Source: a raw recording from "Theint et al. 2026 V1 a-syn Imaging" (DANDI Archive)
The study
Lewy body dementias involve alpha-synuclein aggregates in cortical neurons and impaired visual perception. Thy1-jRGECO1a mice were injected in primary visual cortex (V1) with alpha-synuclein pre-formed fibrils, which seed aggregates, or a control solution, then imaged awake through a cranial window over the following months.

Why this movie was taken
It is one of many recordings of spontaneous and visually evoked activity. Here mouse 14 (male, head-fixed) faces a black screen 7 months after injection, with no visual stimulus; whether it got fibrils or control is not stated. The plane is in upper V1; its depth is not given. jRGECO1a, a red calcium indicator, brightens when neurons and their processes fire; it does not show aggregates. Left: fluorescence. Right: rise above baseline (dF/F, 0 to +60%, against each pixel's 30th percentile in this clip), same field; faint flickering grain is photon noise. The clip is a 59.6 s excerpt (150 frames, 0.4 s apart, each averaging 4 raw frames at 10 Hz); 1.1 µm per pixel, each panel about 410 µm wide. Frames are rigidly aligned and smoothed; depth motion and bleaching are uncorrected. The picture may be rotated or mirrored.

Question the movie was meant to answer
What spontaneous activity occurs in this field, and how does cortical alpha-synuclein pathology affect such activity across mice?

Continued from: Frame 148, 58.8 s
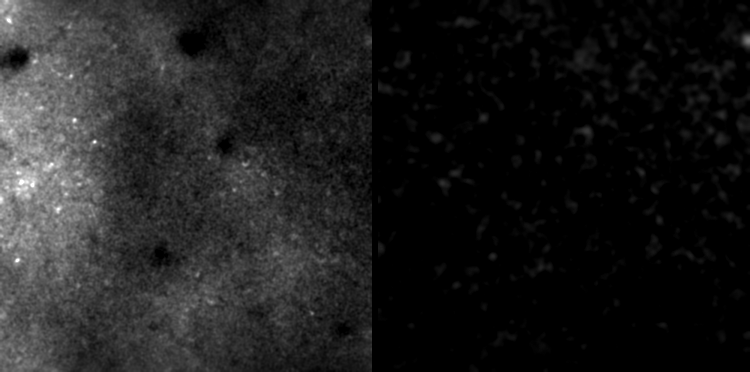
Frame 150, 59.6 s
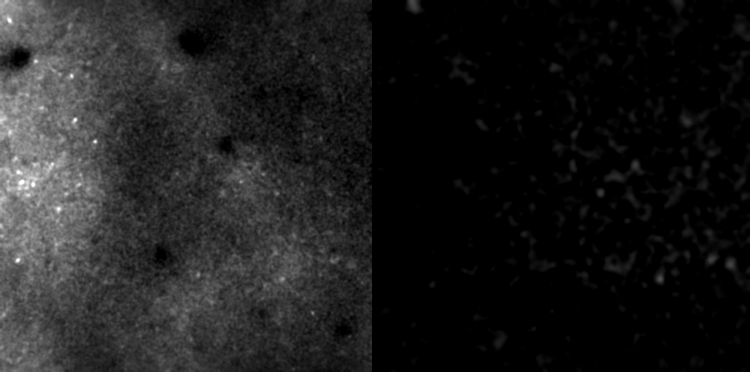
The network passes through its deepest quiet moment of the minute and begins to recover. At 59.2 s the neuropil is about 13% below baseline across the whole field, and even the neuron at the field edge is lost. The bright, inert-looking specks keep their brightness and the tissue pattern is unchanged, which weaker excitation or a large movement would not allow. The fall therefore most likely reflects less calcium in axons and dendrites, as shared input and local firing pause together. Why they pause is not recorded here; the animal's arousal or posture may have changed.

By 59.6 s neuropil recovers weakly on one side only and is still about 4% below baseline on average, so input may be returning unevenly. Near that side's edge one spot is clearly active, probably a soma; two fainter ones and a faint ring beside another vessel are too close to the noise to read as firing.

The minute therefore shows sparse, brief firing of changing cells on top of field-wide swings in the neuropil. Any effect of alpha-synuclein would need comparison across treated and control mice.

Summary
Excitatory neurons in upper visual cortex, driven by recurrent and thalamic input, fire spikes that admit calcium. jRGECO1a brightens, then fades as calcium is cleared. Throughout this minute, small, changing sets of neurons fired briefly, about 250 clear transients in all. On average a transient kept about a third of its peak after 0.4 s and a sixth after 0.8 s, in keeping with the fast decay in Thy1-jRGECO1a mice [PMC6181368]. Some neurons recurred: one fired at 3.6, 8.8, 10.4, 13.6 and 17.6 s, another at 0.0, 7.2, 19.2, 23.2 and 38.0 s. The busiest moments came at 21.2 and 38.0 s, with about eight cells peaking together.

Around them the neuropil swung together, from about 14% above baseline at 7.2 s to 13% below at 59.2 s, with other troughs including 6.0, 14.8, 20.4, 34.8 and 53.6 s. Most lasted one to three frames. Inert bright specks kept their brightness in the troughs, so weaker excitation does not explain them, and vessels and tissue pattern gave no sign of a depth shift. The swings are therefore probably real changes in shared input and local firing. Small movements cannot be excluded.

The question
The movie largely answers the first half for this field. Cell bodies fired sparsely and briefly on top of field-wide neuropil swings. The two were linked: clear cell transients were about ten times rarer in the quietest frames than in the most raised ones, although some cells fired alone, such as the neuron at 53.6 s in a deep trough. Frames at 21.2 and 38.0 s show loose co-activity; those at 20.4 and 59.2 s show the shared pauses. Faint or missed cells and the 0.4 s sampling leave firing rates and exact synchrony uncertain.

It does not answer the second half. One animal of unknown treatment, without aggregate labelling or a comparison, cannot show an effect of alpha-synuclein. Similar field-wide swings occur in recordings from other mice of this study whose treatment is also unstated, so they are no sign of pathology here.

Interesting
1. The neuropil rises and pauses nearly as one across about 400 µm, with opposite parts of the field closely correlated. In other V1 work, neuropil is likewise coherent over at least 200 µm, much more than cells are [PMC5519560]. The troughs may be brief low-activity states shared by many inputs (moderate confidence; cause unknown). Test: record field potential, pupil and locomotion together with a calcium-independent structural channel.

2. Some neurons fire again and again at the same site, such as the one at 37.2, 39.6 and 57.2 s, while many are seen once. They may be more excitable or receive stronger input (moderate confidence that these are recurring cells, low on cause). Neighbouring cells did appear together, as at 29.6 s, but cells active in the same frame were overall no closer than expected by chance. Test: longer recordings with repeated sessions of the same cells, then stimulate single cells optogenetically.

3. Bright specks stayed in place, most visibly from 0.0 to 59.6 s in the brighter side of the field, largely without transients. jRGECO1a is known to accumulate in lysosomes [PMC4846379], including in these Thy1 lines [PMC6181368], so stored indicator is likely, with lipofuscin possible (moderate confidence). They cannot be read as aggregates. Test: spectral or lifetime imaging, then lysosomal and phosphorylated alpha-synuclein staining of the same tissue.

